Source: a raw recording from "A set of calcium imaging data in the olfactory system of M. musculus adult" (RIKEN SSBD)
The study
In vivo two-photon GCaMP imaging (Olympus FV1000) at several stages of the mouse olfactory system: sensory neuron cell bodies, their axon terminals in olfactory bulb glomeruli, and mitral/tufted cell dendrites and cell bodies. The collection compares activity during nasal airflow with activity during odors at several dilutions.

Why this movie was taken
It is one trial (field posterior3, trial 2, airflow rate 100, probably mL/min) of a series that repeats the same field at rates including 50, 100 and 300. It shows mitral/tufted cell dendrites in glomeruli of a living mouse; the GCaMP variant is not recorded. Both panels show the same 509 x 509 µm field (1.99 µm per pixel). Left: fluorescence in gray, fixed contrast. Right: dF/F against the mean of 0-9 s, blurred by 4 µm; black no change, red +30%, yellow +80%, white +150% or more, blue -25%, cyan -50%. 104 frames, 0.429 s apart, 3-frame running mean, 0.0 to 44.2 s of a 45 s recording. Stimulus times are not recorded; onset near 13 s is only inferred from sampled trials of the series, and the end is unknown. No motion or bleaching correction; single sniffs cannot be resolved, and fast flicker or banding may be aliasing.

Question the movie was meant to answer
Does mitral/tufted dendrite fluorescence change during nasal airflow at this rate, and if so where, when and in which direction?

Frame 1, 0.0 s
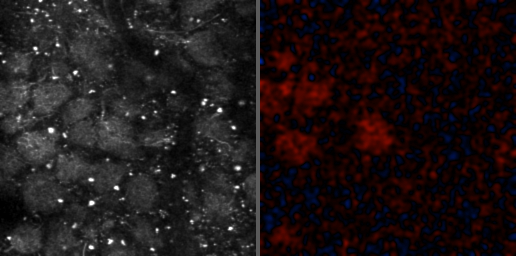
Mitral and tufted cells, the output neurons of the olfactory bulb, fill this field with their apical dendrites. Each rounded, faintly fluorescent territory, roughly 50-90 µm across, is probably one glomerulus, where a dendritic tuft meets sensory axons that, from other work, express a single type of odorant receptor. The darker gaps would hold periglomerular cells and vessels, and the thin bright threads are probably dendrite segments. The scattered bright specks cannot be identified from this frame.

Sensory axons release glutamate onto the tufts, and the resulting depolarization lets calcium in, which brightens GCaMP; local interneurons can suppress the same tufts. Many olfactory sensory neurons also respond to mechanical force, and in earlier imaging airflow drove sensory axons in about half of glomeruli (PMC13116878). The trial asks whether airflow alone drives the bulb's output, and whether it excites some glomeruli while inhibiting others.

The bulb is now in its pre-stimulus state, if the inferred onset is right, but it is not uniformly quiet. Several tufts sit slightly above their own 0-9 s average, by about 5-10%, while most of the field shows only noise. Because these patches match whole glomeruli, they probably reflect ongoing activity, perhaps breathing-driven, shared within each tuft. They could also be the tail of earlier activity. Settling as scanning began is less likely, since other trials of this field do not begin with the same set of raised tufts.

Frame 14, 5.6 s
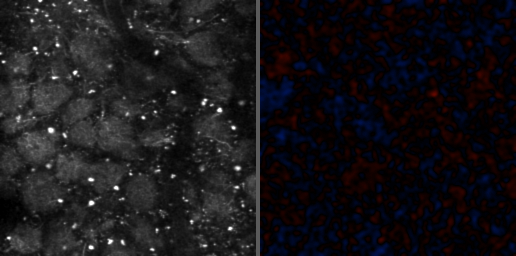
The tufts that began the trial raised have returned to baseline, and the mitral/tufted population is now in a low, fluctuating resting state. Most of the early excess was gone by 0.9 s, a drop fast enough to be the decay of a brief shared calcium event. Because it was strongest in particular glomeruli, ongoing activity explains it better than settling of the scan alone, although a weak field-wide excess of about 2% faded too, so slight settling is possible.

Since then, individual glomeruli have drifted by only about 3-7% without a common direction. One tuft at the field's edge stayed slightly low from about 3 s, while the left-hand tuft dipped and then briefly rose by 3.9 s. This probably reflects breathing-linked or spontaneous input, sampled too slowly to follow. The low tuft need not be inhibited: its reference average includes its own early high. Any airflow response must exceed this spontaneous variation.

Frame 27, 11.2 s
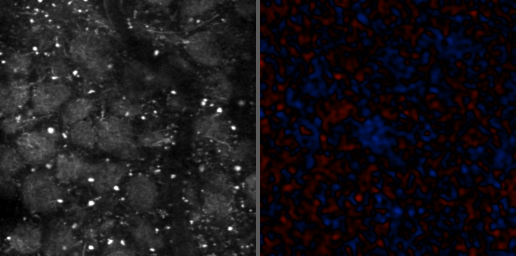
The mitral/tufted tufts are still fluctuating spontaneously before the inferred airflow onset, and the swings now belong clearly to individual glomeruli. The large central tuft is slightly raised at 6.4 s, low at 7.3 s, then climbs from 8.6 s to about +13% at 9.4 s, locally just over 20%, is back at baseline by 10.3 s and about 6% low now. Two adjoining territories below it rise by 6-7% at 9.4 s, while the left-hand glomerulus is about 6% low at 6.4 s and again around 9.4 s.

Opposite changes confined to separate tufts argue against a field-wide focus shift. They probably reflect receptor-specific input rising and falling with breathing, each glomerulus at its own phase, sampled too sparsely to show the true rhythm. Lateral inhibition could also contribute, but so small a dip may be only a trough between bursts. A brief rise of 10-15% in one tuft is therefore not enough to identify an airflow response; it should be larger, sustained or shared by many glomeruli.

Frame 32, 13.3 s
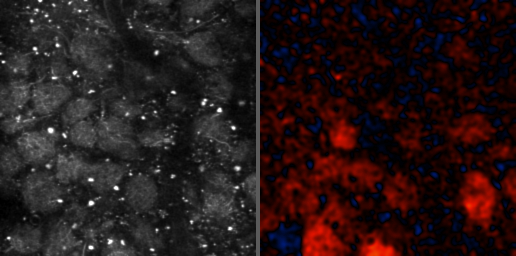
Many mitral/tufted tufts have just been excited together, the first event here to exceed the spontaneous fluctuations. Until 12.9 s, single glomeruli kept drifting by a few percent. Within one frame, several tufts then rise by about 20-30%: two at the field's lower edge, one at the lower right and a compact one beside the central tuft. Adjoining territories, including the pair below the compact tuft, rise by 10-13%.

Airflow is the likely trigger: mechanical force, or traces of odor in the air, could drive sensory axons to release glamate onto these dendrites. A chance deep breath no longer explains the timing, because other trials of this field, at rates 50, 100 and 300, start at the same moment whereas their earlier wanderings do not match. The frame averaging blurs the exact start.

The first responses are selective. The central tuft stays at baseline and the upper field barely changes, so the timing or strength of sensory input probably differs among glomeruli. A lower-left corner glomerulus is about 5% low, still within its resting variation, so it cannot yet be called suppressed. The weak haze between tufts could be out-of-focus dendrites.

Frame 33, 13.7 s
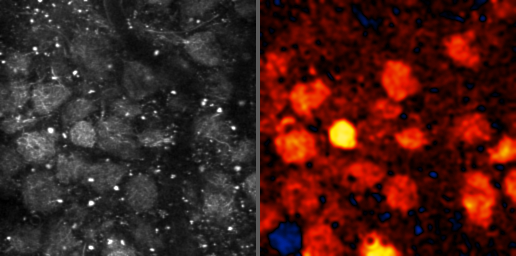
The excitation has grown and spread, so mitral/tufted dendrites in about fourteen glomeruli now carry raised calcium. The compact tuft beside the central one climbs from about 20% to nearly 100% in one frame, the strong lower-edge tuft reaches about 75%, and many others reach 25-50%. Upper-field tufts that had barely changed now join in, so they were late rather than unresponsive. Fine dendrites also brighten within the left-hand tufts, in place, which favours calcium entry over movement.

Timing and strength differ by glomerulus: the other early lower-edge tuft has already stopped rising, at about 25%, and the central one reaches only about 14%. Probably each receptor type delivers its own amount of airflow-driven input, shaped by local circuits.

The lower-left glomerulus has fallen to about 10% below baseline across its whole territory, now beyond its earlier dips. It started down in the same interval as the excitation. This suggests suppression, perhaps by GABA-releasing interneurons that other glomeruli recruit, though lost ongoing sensory input could look the same.

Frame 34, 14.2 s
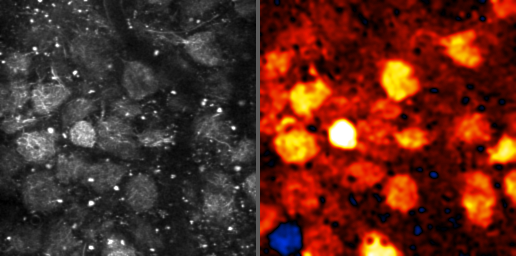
Airflow-period excitation is still building in most mitral/tufted tufts. The compact tuft jumps from nearly 100% past the 150% display limit, and its raw fluorescence implies about 175%. The left-hand, upper-left and upper-field tufts roughly double to 60-80%, the right-edge tuft reaches about 90% and the strong lower-edge one about 110%. The lower-right tuft gains less, to about 50%. The early lower-edge tuft beside the suppressed glomerulus holds near 25%.

Much of this climb comes from the three-frame average. The tufts' profiles fit a near-step in calcium entry within one or two frames, with upper-field tufts about one frame (0.4 s) behind the lower ones. Late tufts may receive weaker or slower sensory input, or be sampled at another breathing phase.

The central tuft now rises to about 30%, clearly above its spontaneous peak of about 13%, so it too has joined the response; surrounding haze may contribute. The lower-left glomerulus deepens to about 14% below baseline while its neighbours brighten, so its suppression is local, favouring inhibition or lost input over a field-wide shift.

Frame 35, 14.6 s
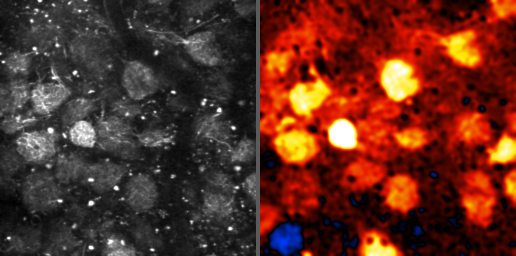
Airflow-period excitation is near its peak, and the mitral/tufted tufts now split into those still gaining calcium and those already losing it. The upper-central tuft climbs from about 75% to 115%, the upper-left one from about 80% to 110% and the right-edge one from about 90% to 115%, while the left-hand tuft gains only slightly, to about 85%. The compact tuft's dF/F stays above the display limit, but its raw fluorescence suggests a peak near 230%.

Meanwhile the lower-right tuft slips from about 50% to 40%, a weak lower-left territory dims, and the early lower-edge tuft falls from 23% to about 4%. That tuft held one level for three frames and then dropped, as the three-frame average would show for a single burst of about one frame (0.4 s). Its input was probably brief, or quickly cut short by local inhibition. The first response of the left-hand tuft in the pair below the compact one is also ending, from about 22% to 10%.

The suppressed glomerulus deepens slightly further, to about 18% below baseline, without recovering as its neighbour fades.

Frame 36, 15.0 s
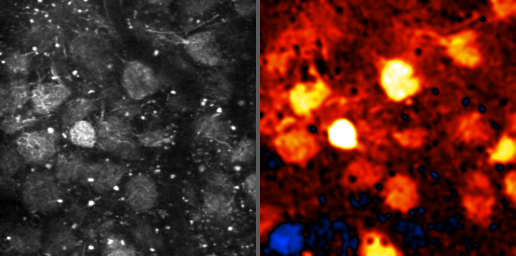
Calcium is now falling in most of the excited mitral/tufted tufts, while a few hold their level, so the population response has passed its peak within about 2 s of its start. The left-hand tuft drops from about 85% to 50% across its whole territory, and the upper-right tuft and the small one right of the central tuft also fade. The upper-left tuft just above it eases only from about 110% to 95%, and the upper-central one holds near 120%. The compact tuft is still beyond the dF/F display limit, but its raw fluorescence has begun to decline slightly.

Decline now separates adjoining tufts, so a field-wide focus change cannot explain it. Sensory drive is probably adapting or being curbed by interneurons at different rates in each glomerulus; a pause between breaths could look similar, but the same tufts fall at the same time in repeat trials.

The early lower-edge tuft is back at baseline. Its suppressed neighbour stays about 18% low.

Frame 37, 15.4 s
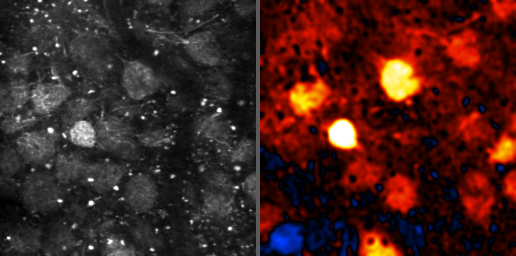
Calcium is now clearing from most of the excited mitral/tufted tufts, leaving sustained excitation in only a few glomeruli. The left-hand tuft falls from about 50% to 13% above baseline and almost merges with its surroundings, and the small tuft right of the central one fades similarly. The round tuft in the lower middle never exceeded about 50%, against 85% for the left-hand tuft, yet it still holds just over 30%. Peak size alone therefore does not set how long a response lasts, and this order recurs in repeats. Sensory drive has probably nearly stopped in one glomerulus and continues, or is less inhibited, in the other.

The upper-left tuft eases to about 70%, the upper-central one to about 110%, and the strong lower-edge tuft to about 70%. The compact one remains beyond the dF/F limit, although its raw fluorescence keeps easing. The haze between tufts also fades, as expected if it came partly from out-of-focus active dendrites.

The suppressed glomerulus stays about 18% low although many neighbours have quietened. Its inhibition, if that is the cause, may outlast their activity or come from tufts still active; lost sensory input also fits.

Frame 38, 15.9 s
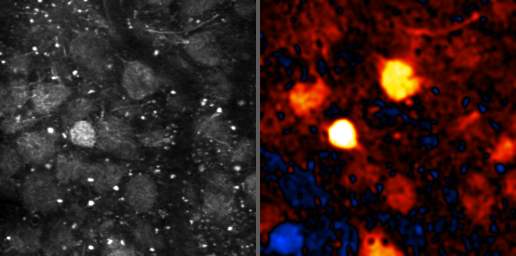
Calcium is now falling even in the tufts that held their excitation longest, so the mitral/tufted response is winding down at different rates. The upper-left tuft drops from about 70% to 45%, the upper-central one from about 110% to 90%, and the strong lower-edge and right-edge tufts fade to about 55% and 35%. The compact tuft still exceeds the dF/F display limit, but its raw fluorescence has dropped from a peak near 230% to about 180%. Sensory drive is probably adapting, or GCaMP is reporting calcium clearance after input stopped.

Near the upper-right tuft, a fine branch that lit with that tuft has faded with it, leaving the longer thread beside it visible. These processes brightened and dimmed in step with the tuft, so they are probably neurites carrying the same excitation rather than signs of a focus shift; the field itself has moved well under 1 µm.

A territory up and to the left of the suppressed glomerulus is about 4% low, within resting variation. The suppressed glomerulus itself stays about 19% low.

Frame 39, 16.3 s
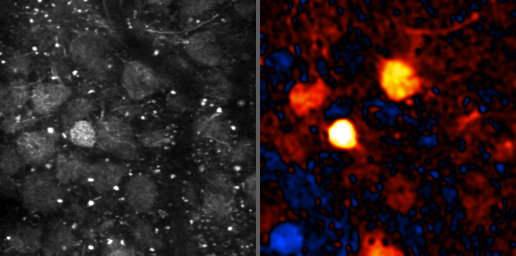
Calcium keeps clearing from the excited mitral/tufted tufts, and the differing speeds suggest that sensory drive has ended in some glomeruli but lingers in others. The right-edge tuft halves from about 36% to 18% above baseline in one frame, whereas the upper-central one slips only from about 90% to 70%, with parts of its territory dimming more than others. If the indicator clears similarly in both, the slower tuft is probably still receiving some input. The compact tuft remains beyond the dF/F display limit, but its raw fluorescence continues down to about 160%.

Weak dips of about 4-6% now appear in an upper-left territory, just above the compact tuft and below the upper-central one. They are still within resting variation, but the same territories dip after the onset response in repeats at this rate, so delayed inhibition or lost ongoing input is more likely than chance. The suppressed lower-left glomerulus stays about 20% low, showing no recovery as the excitation fades.

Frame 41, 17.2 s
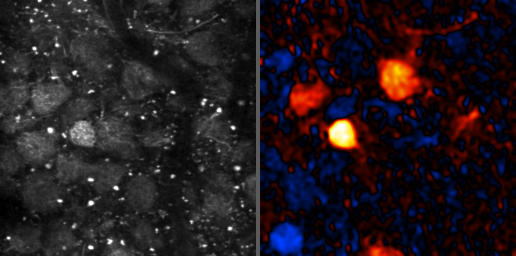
Mitral/tufted excitation is now retreating into four tufts, and all of them are losing calcium. The compact tuft drops back inside the display range, to roughly 130% above baseline, continuing a decline from its peak near 230% that raw fluorescence had already shown. The upper-central tuft slips from about 70% to 50% and the strong lower-edge one from about 40% to 23%, while the upper-left tuft eases only from 38% to 30%. The right-edge tuft has nearly returned to baseline, and so have the weak lower-field territories. This gradual loss probably reflects weakening sensory drive plus calcium clearance, rather than an abrupt stop to all input.

The territory just above the compact tuft now dips about 8% across most of its area, and an upper-left territory about 10%, more coherently than before. Both repeat in other trials at this rate and stop at glomerular borders, so focus change or bleaching is a poor explanation; delayed inhibition or lost ongoing input fits better. The lower-left glomerulus, about 20% low, remains the only strong suppression.

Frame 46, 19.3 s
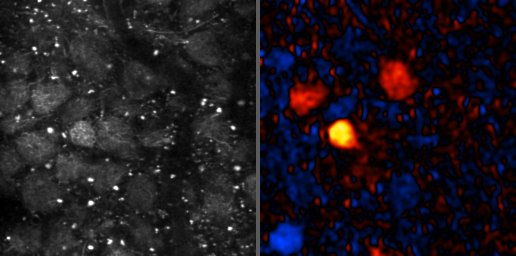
Calcium loss has slowed in the last active mitral/tufted tufts, so the response is settling into a weak, sustained phase in a few glomeruli. The compact tuft falls from about 130% to 95% by 18.0 s, pauses there, and is at about 86% now; the upper-central tuft drops from about 50% to 25% by 18.4 s and then holds, while the upper-left one levels off near 25%. This weakens the earlier reading that the response was simply winding down. Clearance alone should keep lowering calcium, so these tufts probably still receive reduced, adapted input, although slow indicator decay could contribute.

The dips above the compact tuft and in the upper-left territory hold at about 8-10%. The field's small sideways drift, well under 2 µm, could not dim whole tufts, so local inhibition or lost input is the better explanation. The lower-left glomerulus stays about 20% low. The left-hand tuft has slipped to about 6% below baseline, still near resting variation, although repeats at this rate show the same slight undershoot.

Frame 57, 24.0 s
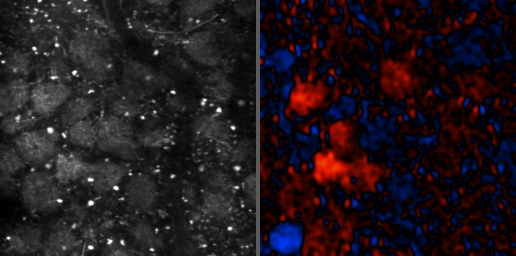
Mitral/tufted excitation is no longer just fading: two adjoining tufts below the compact one gain calcium while the older responders decline. The left of the pair jumps from near baseline at 23.2 s to about 33% at 24.0 s, locally 40%, and brightens plainly in raw fluorescence, while its neighbour rises to about 15%. Both also responded at airflow onset. The burst is not a chance event, because the left tuft starts up at 23.6-24.0 s in five other trials of this field.

It is probably an off-response to the end of airflow: in a trial at rate 300, tufts that stay excited through the flow begin to collapse at about 23 s. Release from inhibition or a change in breathing as the flow stops could drive it. Here too, the upper-central tuft drops from about 23% to 13% in the last 0.9 s. The compact tuft falls to about 40% by 20.6 s, stays near there until 22 s and then sinks to 17%. The upper-left tuft holds near 25%, which best supports continued drive there.

The lower-left glomerulus remains about 20% low even as the territory beside it rises by about 10%, so its deficit is still local.

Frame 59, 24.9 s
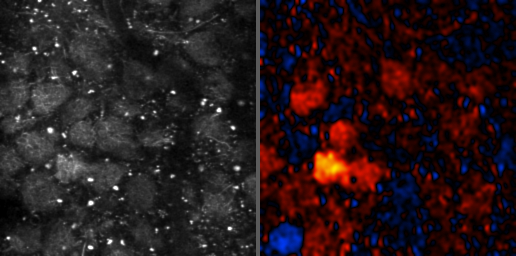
The late burst in the adjoining pair of mitral/tufted tufts is still building, and it far exceeds the weak rise this pair showed before airflow. The left tuft climbs from about 33% to 60% above baseline, locally over 70%, with the larger step first, so calcium entry may be nearing its peak. Its neighbour rises to about 23%, which suggests two glomeruli with related but unequal drive.

The compact tuft stops falling and recovers slightly to about 24%, a left-edge territory rises to about 17%, and small gains of 8-12% appear in several other tufts. The left-edge gain recurs at this time in other trials of the field, including one at rate 300, while most of the smaller gains recur only at rates 50 and 100. This fits an off-response as flow ends, with the pair most sensitive to it, better than a chance breath. In other work, some juxtaglomerular neurons fire at odor offset (PMC3578271), so offset signals do exist in this layer.

The upper-left and upper-central tufts barely change. The lower-left glomerulus has edged up only from about 19% to 16% low, so whatever excites the pair does not quickly relieve its suppression.

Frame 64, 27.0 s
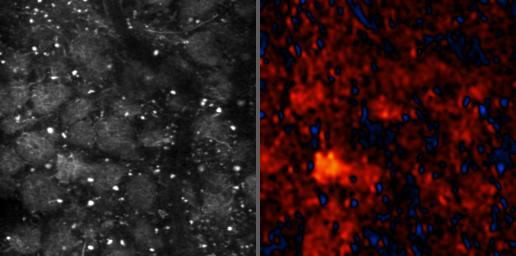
The long suppression of the lower-left glomerulus has lifted. Its mitral/tufted dendrites recover slowly until about 25.7 s, from 16% to 13% low, then regain calcium across the whole territory and reach baseline by 27.0 s, with raw fluorescence slightly brighter too. Recovery rules out bleaching as the cause of this deficit. Over the same period the compact tuft falls from about 24% to 5%, and the shallow dips above and to the left of the compact tuft disappear.

Excitation and suppression ending together suggests a shared cause has been withdrawn, probably the airflow, since the recovery comes at nearly the same time in other trials. It lags the pair's burst by about 2 s, so inhibition or indicator recovery may be slow. A weak field-wide brightening, also present in repeats at this rate, may add to the recovery, but not to the falling tufts.

The late pair eases to about 47% and 18%; its earlier start fits an off-response that leads the slower release from suppression. A small tuft above the central one newly rises to about 20%, and a left-edge territory holds near 20%. Both gains recur in repeats, so they probably belong to the same post-flow change.

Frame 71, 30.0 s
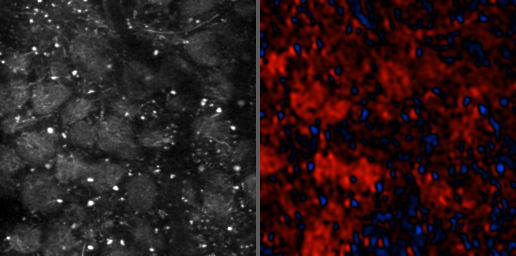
The mitral/tufted population is losing its off-response in the late pair while a slow, weak excitation grows elsewhere. In the pair, the left tuft loses calcium steadily, from about 47% to 20% above baseline, while its neighbour creeps up to 27% by 28.7-29.2 s and then eases. Their opposite trends suggest related but separately controlled inputs, not one common signal fading.

Other tufts gain calcium: an upper-left edge territory climbs from about 5% to 22% and the tuft above the compact one from 8% to about 20%, while the early lower-edge tuft reaches 20% at 28.7 s and then eases. The first two had dipped by 8-10% during the sustained phase. These rises recur in the same tufts in repeats at this rate, so they are probably a rebound after flow, or renewed breathing-linked input, rather than random resting variation. The small tuft above the central one meanwhile eases from about 20% to 12%.

The formerly suppressed glomerulus rises from baseline to about 7% above it, so its recovery is holding and may be starting to overshoot.

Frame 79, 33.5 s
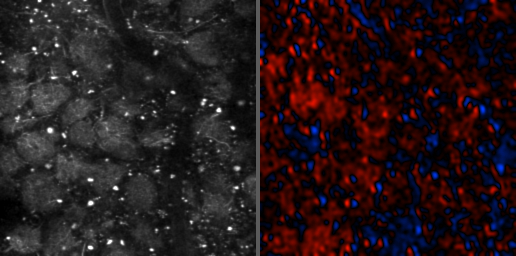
Mitral/tufted output reaches a weak post-flow maximum in several glomeruli and then begins to sink. The late pair holds near 20-25% until 30.9 s, then both its tufts lose calcium together, to about 5% and 11% above baseline. They separated earlier but decline in parallel now, so their inputs may be partly shared. The tuft above the compact one peaks at about 23% at 30.5 s and an upper-left edge territory at about 26% at 30.5-30.9 s, then both fade; a left-edge tuft reaches about 20% near 31.5 s, and the upper-left responder stays near 17-20%. Staggered peaks this small could each be breathing-linked, but raised levels in these tufts at this time recur in most repeats at this rate, so a shared post-flow rebound probably underlies them.

The lower-left corner territory, the formerly suppressed glomerulus, overshoots to about 19% by 31.8 s, then eases. Repeats at this rate also show a later overshoot, which favours rebound from suppression, although its neighbour is active too and shared input could contribute.

The tuft left of the compact one stays within about 6% of baseline, so no separate inhibition need be invoked there.

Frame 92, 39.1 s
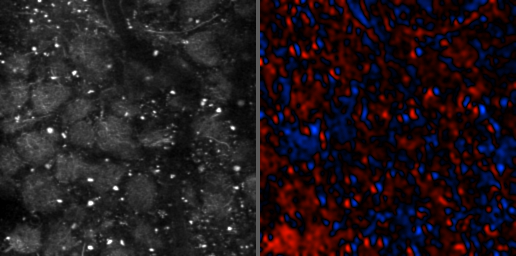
Mitral/tufted output is now close to rest, with glomeruli again rising and falling separately by small amounts. The tuft left of the compact one is 1-4% low until 34.3 s, rises to about 7% above baseline at 35.6 s, then falls to about 7% low by the end. This range matches its pre-airflow variation, so fluctuating sensory input, probably linked to breathing, is enough to explain it. The central tuft is at or just below baseline at 36.0 s while this one is raised, so they do not share one signal.

The formerly suppressed corner glomerulus dips to about 3% at 35.2 s, climbs again to 17% by 37.3 s and stays near 19%, while its neighbour eases only slightly. The second climb is not synchronised across trials, so it looks like renewed fluctuating input. Yet the glomerulus also stays raised on average in repeats, so the fluctuation probably rides on a lasting post-suppression rise.

The upper-left responder fades from about 16% to 8%, and the left tuft of the late pair reaches baseline while its neighbour falls to about 4%. Little clear excitation from the earlier responses remains apart from a residual of about 10% in the early lower-edge and left-edge tufts.

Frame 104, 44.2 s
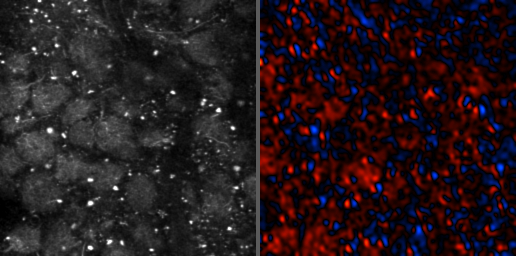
Mitral/tufted output ends the trial in a weak, fluctuating state close to the one before airflow, with no second strong shared response. The small tuft right of the central one peaks at about 11%, locally just over 20%, near 42.5 s and is quiet by 43.3 s. The right member of the late pair rises from about 41 s and reaches about 17% at the end, while its partner reaches only 6%, so the two can be driven separately. The central tuft drifts from about 7% above baseline to 5% below and back, and the tuft left of the compact one returns to baseline by 44.2 s. Breathing-linked or spontaneous input, curbed locally by interneurons, probably explains these changes.

The formerly suppressed corner glomerulus swings between about 1% and 19%, ending near 12%. Swings this fast favour fluctuating input, but its raised average, like a residual of about 10% in a few other tufts, means the bulb has not fully returned to its starting level.

Across the trial, the shared excitation from 13.3 s, the corner suppression and the pair's late burst near 24 s all recur at the same times in other trials of this field. They are therefore locked to the stimulus protocol, although no trial without flow is available to separate airflow from something delivered with it.

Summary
Mitral and tufted cells collect sensory axon input in glomeruli, each probably serving one receptor type, while local interneurons limit their output. GCaMP reports calcium in their dendritic tufts. Until 12.9 s, single glomeruli fluctuated separately, mostly by 3-13%, probably with breathing-linked input. From 13.3 s, many tufts were excited within about 1 s, most of them by 35-120% at peak; one compact tuft reached about 230% by its raw fluorescence. One lower-left glomerulus instead began to fall in the same interval and settled about 20% low.

Most excited tufts lost calcium from 15.0 s and were near baseline by 16-17 s, but three stayed active until about 23 s, probably on weaker, adapted input. Several other tufts dipped by 5-10%. Near 24 s two adjoining tufts brightened, peaking at 24.9 s with about 60% in the stronger, and the suppressed glomerulus recovered by 27.0 s, probably because airflow had stopped. A weak excitation of 15-25% then rose in several tufts, including some that had dipped, and faded toward a fluctuating resting state.

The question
Yes, fluorescence changes, in both directions. About fourteen glomeruli rise from 13.3 s; the frames at 13.7-14.6 s show this best. Most increases last 2-3 s, and the frame at 17.2 s shows the few tufts still strongly active. The lower-left glomerulus decreases, visibly at 14.6, 16.3 and 24.0 s, and the late pair brightens at 24.0-24.9 s. Whole-territory boundaries, opposite signs, recovery and sideways drift below 2 µm argue against movement or bleaching as the main cause. Five other trials of this field, at rates 50, 100 and 300, show the same onset, the same suppressed glomerulus and the same late burst, while fluctuations before onset do not repeat. The changes are therefore locked to the stimulus. Flow probably lasted from about 13 s to 23 s: at rate 300 several tufts stay excited until then and collapse. Airflow force cannot be separated from trace odors carried in it, because no trial without flow was examined.

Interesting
1. The suppressed glomerulus stays low for about 12 s, outlasting most excitation, then overshoots. Strong lateral inhibition reaches a mitral or tufted cell from only about 5% of surrounding glomeruli in other work (PMC6367436), which would fit a single strongly suppressed glomerulus. I am confident of the decrease but not its cause. Imaging its sensory terminals while blocking GABA receptors locally would help separate lost input from inhibition.

2. Response duration does not follow peak size. The left-hand tuft peaked near 85% and the round lower tuft near 50%, yet at 15.4 s they were at about 13% and 32%, in an order that repeats. In one rate-300 trial, peaks in most tufts were similar to those here but several tufts stayed excited about 8 s longer. Flow rate may therefore set how long some glomeruli are driven more than how strongly they start; more trials per rate should test this.

3. The left tuft of the adjoining pair responds to both onset and, probably, offset: a brief rise to about 22% at 14.2 s, quiet during flow, then about 60% at 24.9 s. The late burst is certain and its link to flow end likely, but a fixed delay from onset is not excluded because flow duration did not visibly vary. Trials with different flow durations, together with breathing records, would decide.

